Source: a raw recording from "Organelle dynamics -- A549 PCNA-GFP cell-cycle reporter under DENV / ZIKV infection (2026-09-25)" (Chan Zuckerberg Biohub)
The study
Live A549 human lung adenocarcinoma cells, endogenously tagged with PCNA-GFP, were left uninfected or infected with Dengue or Zika virus at MOI 5 (70,000 cells seeded per well). They were imaged in 3D on the mantis correlative label-free and light-sheet microscope. 33 fields were filmed per condition.

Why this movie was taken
It is one uninfected-control field (well C2) of a collection made to compare the cell-cycle reporter with and without infection; it was not chosen for its content. Left: PCNA-GFP fluorescence (white), a reporter of DNA replication foci in S phase. Right: label-free phase of the same field, one plane. There are 91 frames, 30 min apart, from 3 to 48 h after the other wells were infected; 0.227 µm per pixel. Fluorescence is a projection that may not span the cells' whole depth, reduced in size, at gamma 0.55 and fixed contrast; the brightest parts can saturate. Bleaching, drift and focus are uncorrected. Virtual-stain channels are not shown. Fields of one well can overlap, so they are not independent replicates.

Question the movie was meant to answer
How do the PCNA signal, the nuclei and the appearance of the cells in phase behave over about two days without virus, as a reference for the infected wells?

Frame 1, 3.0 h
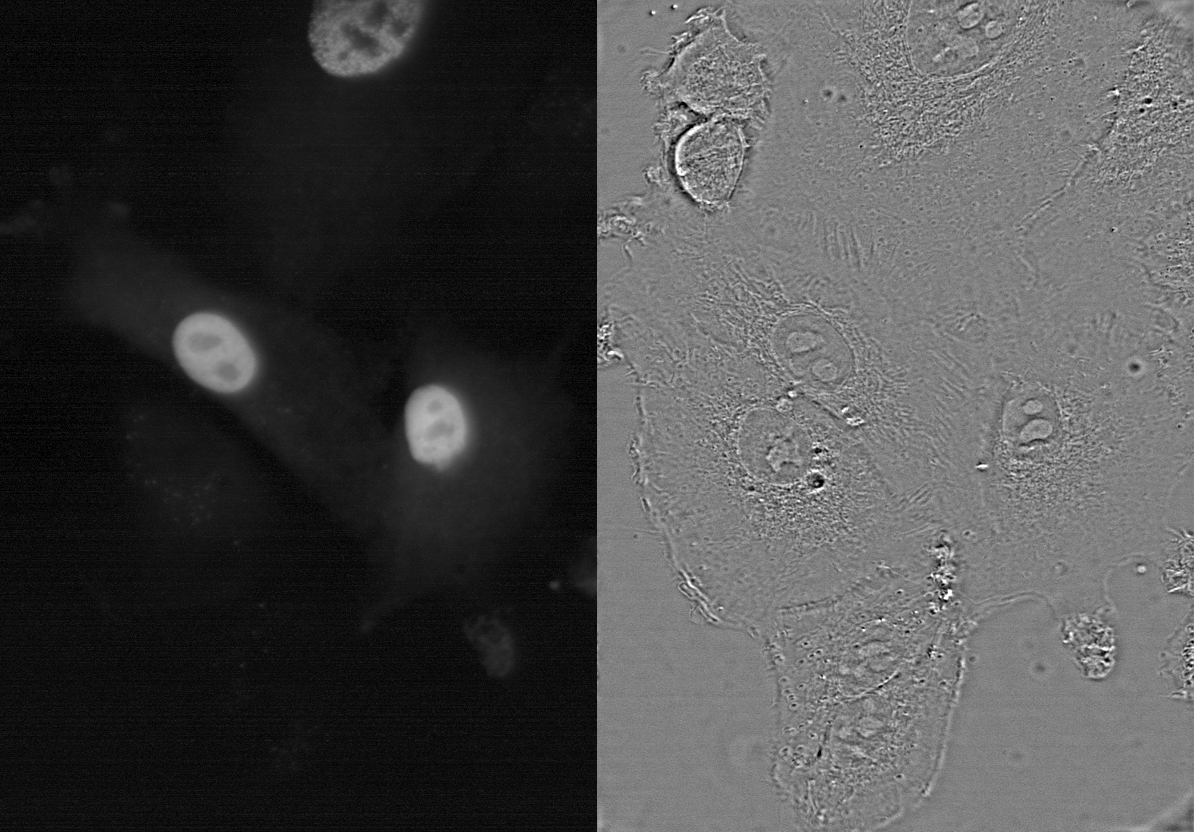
These are A549 lung carcinoma cells, spread flat and growing without virus, whose division cycle can be followed through PCNA. PCNA is a ring-shaped clamp that holds DNA polymerases on the template. From other work, most of it diffuses through the nucleoplasm in G1 and G2, while in S phase it is loaded at replication sites, first as many fine foci, later as fewer, larger ones, and it disperses through the cell when the nuclear envelope breaks down at mitosis. The next two days should show how often uninfected cells pass through these states, the baseline for dengue and Zika wells.

At 3 h, three nuclei carry clear PCNA-GFP. The two central ones are smooth apart from dark nucleoli, which match the dense bodies in phase, so they are not visibly replicating; one image cannot separate G1 from G2. The large nucleus at the top edge is granular, probably in S phase. Faint cytoplasmic signal outlines the labelled cells. Several intact neighbours, including the one touching the left-central cell, have nuclei in phase but almost no PCNA-GFP. That neighbour's faint granular glow lies beside its nucleus rather than in it, so it is probably autofluorescence and the tag is missing or very weak, though low PCNA in quiescent cells is possible. Two compact cells lying against each other at the upper left may be daughters still respreading after division, or poorly attached cells.

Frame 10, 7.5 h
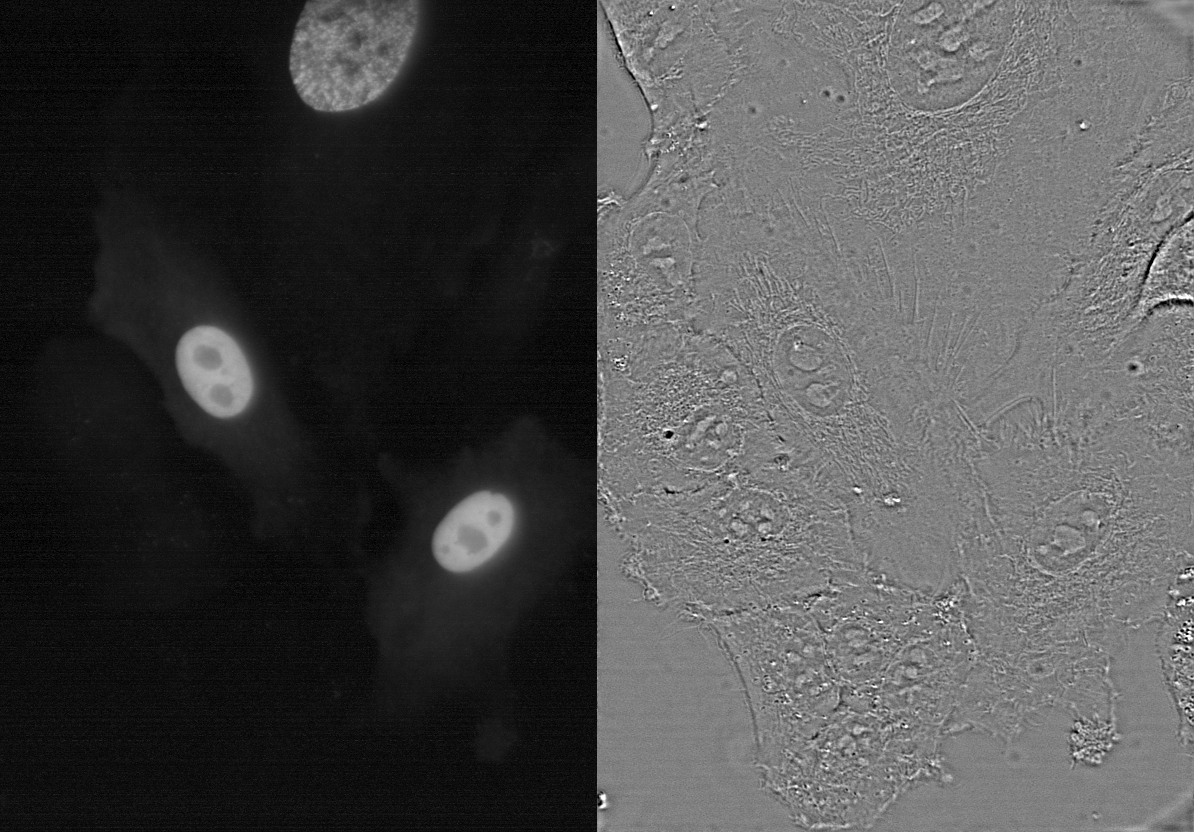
The PCNA-poor cells are dividing, so their weak signal does not mean quiescence; the tag is probably absent or very poorly expressed. The neighbour of the left-central cell, still flat at 5 h, rounds at 5.5 h, is two compact cells by 6 h, and has respread as two cells with separate nuclei by 7 h. In the bottom group, one cell rounds at 5 h and is a compact pair by 5.5 h, and the cell below it rounds at 6 h; four nuclei are visible by 7.5 h where there were two, so both probably divided. Rounding and respreading thus take only an hour or two. The compact upper-left pair flattened by 4 h and both cells have nuclei, so they were probably new daughters.

Among labelled cells, none divides. The central nuclei stay smooth, without replication foci; the right one swells slightly and loses its lumpy outline, perhaps as an early G1 nucleus expanding. The large top nucleus remains granular for 4.5 h, with finer, more widespread speckles, supporting ongoing S phase.

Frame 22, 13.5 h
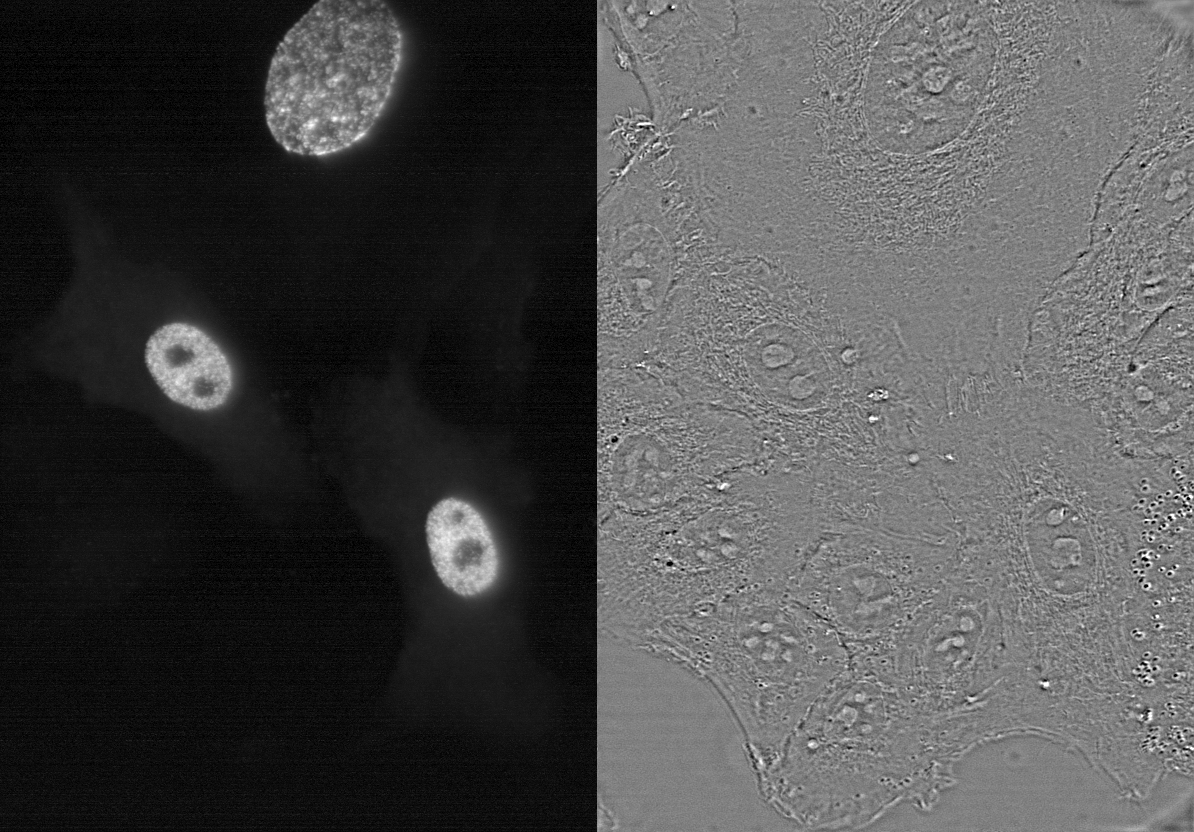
Both central cells cross from G1 into S phase: their PCNA-GFP, smooth until 10 h, condenses into many foci. The left nucleus shows faint speckles at 10.5 h while the right is still smooth; by 11 h both are strongly punctate, so entry takes an hour or less. As PCNA is loaded onto chromatin at replication sites, the unbound pool probably falls, which would explain why the nucleoli now stand out darker. By 13.5 h the foci are finer and more even, filling the nucleoplasm, as expected of early S. This settles the earlier ambiguity: these nuclei were in G1, for at least 7 h of filming. Their near-synchrony suggests sister cells, though their birth was not seen.

The large top nucleus is further along: its fine speckles give way to fewer, brighter foci, some along the nuclear edge, consistent with mid-to-late S, when peripheral heterochromatin replicates.

In phase, the PCNA-poor bottom cells spread apart, and the rounded cell at the right edge flattens by 9 h.

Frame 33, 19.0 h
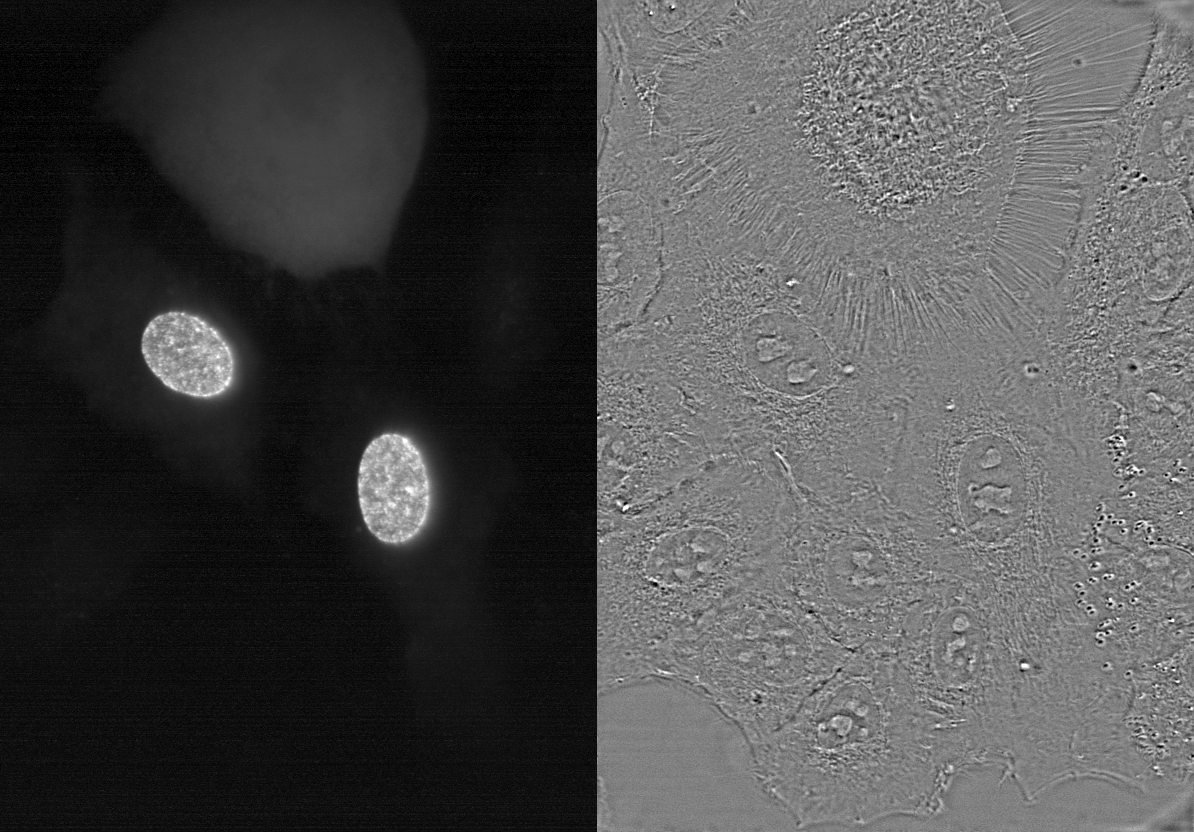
The large top cell finishes S phase, passes through a short G2 and enters mitosis. Its PCNA foci become fewer and brighter until 16 h, as in late S, then shrink to scattered spots at 16.5 h and are nearly all gone by 17 h, leaving a smooth nucleoplasm with dark nucleoli: PCNA has unloaded as replication ends. By 19 h the signal fills the cell evenly and dimly, so the nuclear envelope has broken down and nuclear PCNA has been diluted into the cytoplasm. Phase agrees: nucleus and nucleoli have vanished into a granular mass, and the retracting margin leaves radial retraction fibres, which probably keep it anchored. G2 lasted only about 1.5–2.5 h, after at least 13.5 h of S phase; in HeLa, the same interval from last PCNA focus to envelope breakdown was about 2 h [PMC3447815]. Chromosomes are unlabelled, so the mitotic stage is uncertain.

The two central nuclei progress together from early toward mid S. Their PCNA shifts to the nuclear rim and into the formerly dark nucleolar areas, while phase still shows nucleoli, so replication is probably reaching peripheral and perinucleolar heterochromatin rather than nucleoli dissolving.

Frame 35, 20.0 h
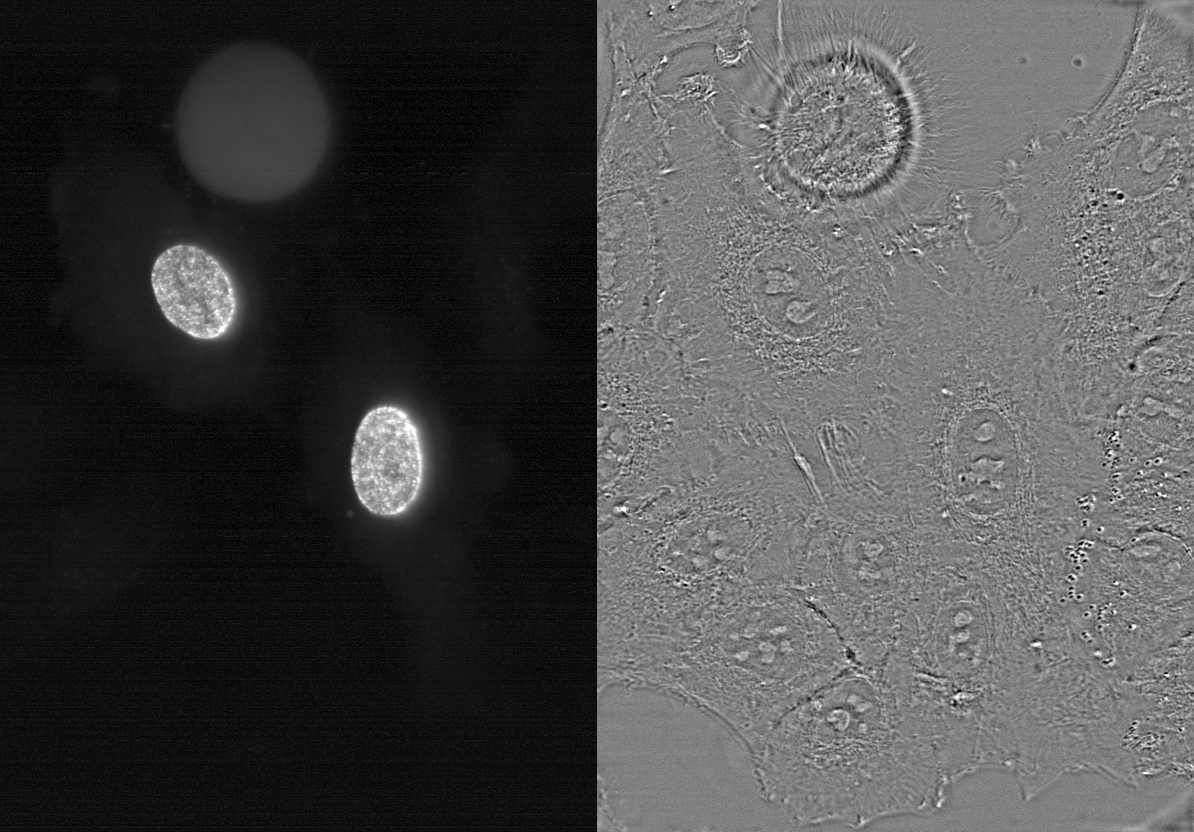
The dividing top cell completes mitotic rounding. Between 19.0 and 19.5 h it pulls its broad sheet of cytoplasm into a near-sphere, and by 20 h it is more compact still. In other cells, cortical actomyosin tension and osmotic pressure drive this rounding as focal adhesions disassemble, giving the spindle room; that is probably the case here. Retraction fibres still radiate onto the vacated substrate, likely marking its former adhesions and holding it in place. PCNA-GFP stays diffuse throughout the cell, with no nucleus re-forming and no cleavage furrow at 20 h, so it has not divided an hour after its envelope was first seen broken down. Metaphase is plausible, but unlabelled chromosomes cannot confirm it.

The left-central nucleus moves steadily toward the rounding cell, the right-central one less and the bottom cells hardly at all. The near neighbours are probably spreading into freed space or being pulled along. Both central nuclei keep rim and interior PCNA foci, so they remain in S phase.

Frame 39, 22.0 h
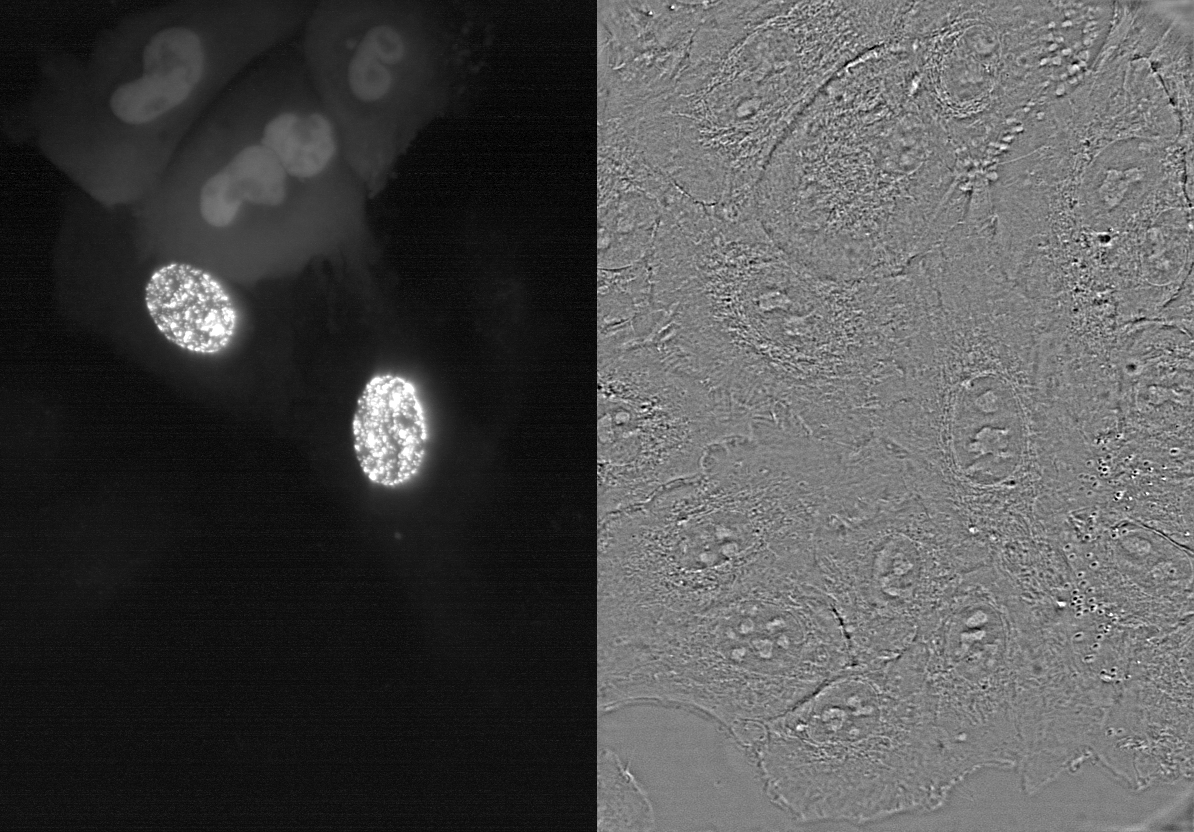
The rounded top cell divides into more than two parts, so its mitosis was multipolar. At 20.5 h it is a blebbing, three-lobed mass, about 1.5 h after envelope breakdown was first seen. By 21 h there are three main cell bodies and a small fourth between them. By 21.5 h that fourth body is no longer separate, and the middle cell holds two nuclear masses, so a furrow probably regressed, leaving a binucleate cell. Three daughters sharing about four nuclei suggest a tetrapolar spindle. Extra centrosomes, perhaps after an earlier failed division, would fit this cell's large size, but spindle and chromosomes are unlabelled. Unequal chromosome sharing is likely: the daughter nuclei differ in size, and from 21.5 h a small round PCNA-positive body lies beside the smallest, bilobed one, probably a micronucleus around a stray chromosome.

The daughters re-import PCNA by 21 h and respread by 22 h; their smooth but lobed nuclei fit early G1. Because no virus was added, such errors belong to the baseline.

Both central nuclei shift to fewer, larger, brighter PCNA foci, moving from mid toward late S about 11 h after entry.

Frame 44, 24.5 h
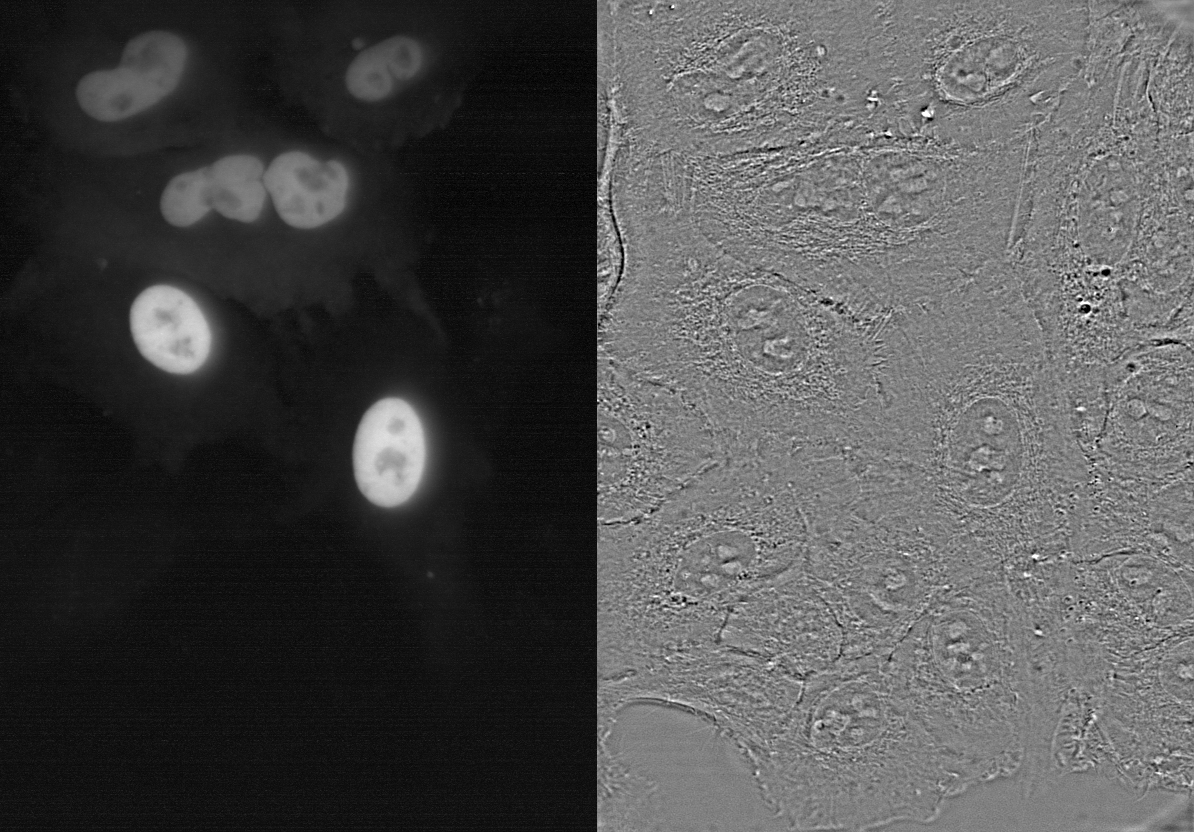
Both central cells finish DNA replication and enter G2. Their late-S foci thin out first in the left nucleus, which by 23 h keeps mainly scattered foci near its rim and nucleoli while its diffuse PCNA rises; the right nucleus is still packed with foci. By 23.5 h both are smooth with a few residual spots, nearly gone by 24 h, and the nucleoli are dark again. PCNA has probably been unloaded as the last heterochromatin was copied, refilling the free pool. S phase therefore took about 12–13 h, and the left cell led at both entry and exit.

The middle multipolar daughter stays binucleate, supporting failed cytokinesis. Its nuclei enlarge and nucleoli become distinct while cytoplasmic PCNA dims, probably through import and thinning of the spreading cell; smooth PCNA fits G1.

A PCNA-poor bottom cell loses its visible nucleus by 23.5 h and rounds by 24 h, with a bar resembling a metaphase plate. By 24.5 h it has flattened, probably after dividing, though daughter nuclei are not clear.

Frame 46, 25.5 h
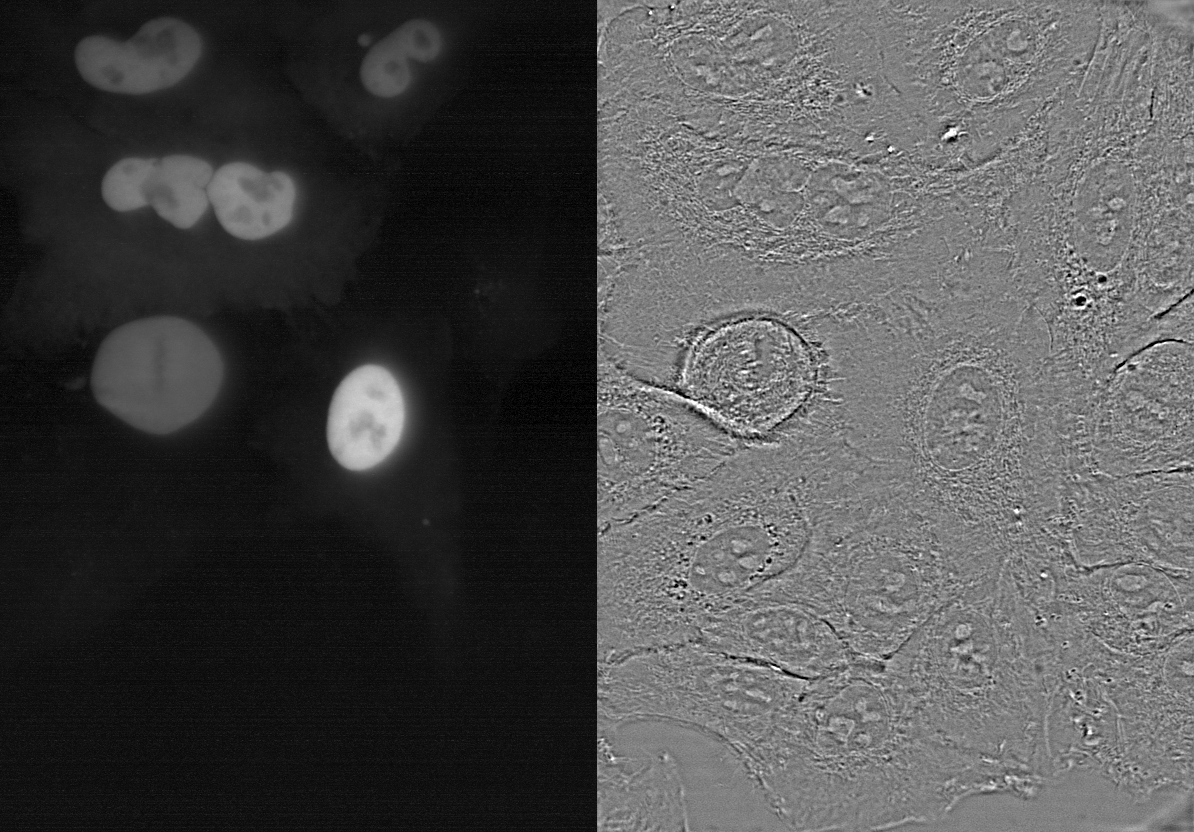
The left-central cell leaves G2 and reaches metaphase within an hour. At 24.5 h its PCNA-GFP is still confined to a smooth nucleus; by 25 h the envelope has broken down, and PCNA spreads dimly and evenly through a cell that is already retracting, with nucleus and nucleoli gone in phase. By 25.5 h the cell is round, and a narrow straight bar crosses it, poor in PCNA and visible in phase too. This is most likely the metaphase plate seen edge-on, with condensed chromosomes excluding free PCNA. A single plate suggests a bipolar spindle, unlike the multipolar top cell. G2 lasted only about 1–1.5 h.

The right-central cell keeps a smooth, intact nucleus, so it remains in G2 and its partner leads again. The multipolar daughters stay smooth, without replication foci.

Among the PCNA-poor bottom cells, two neighbouring nuclei with clear nucleoli now stand where the mitotic cell flattened, supporting its division.

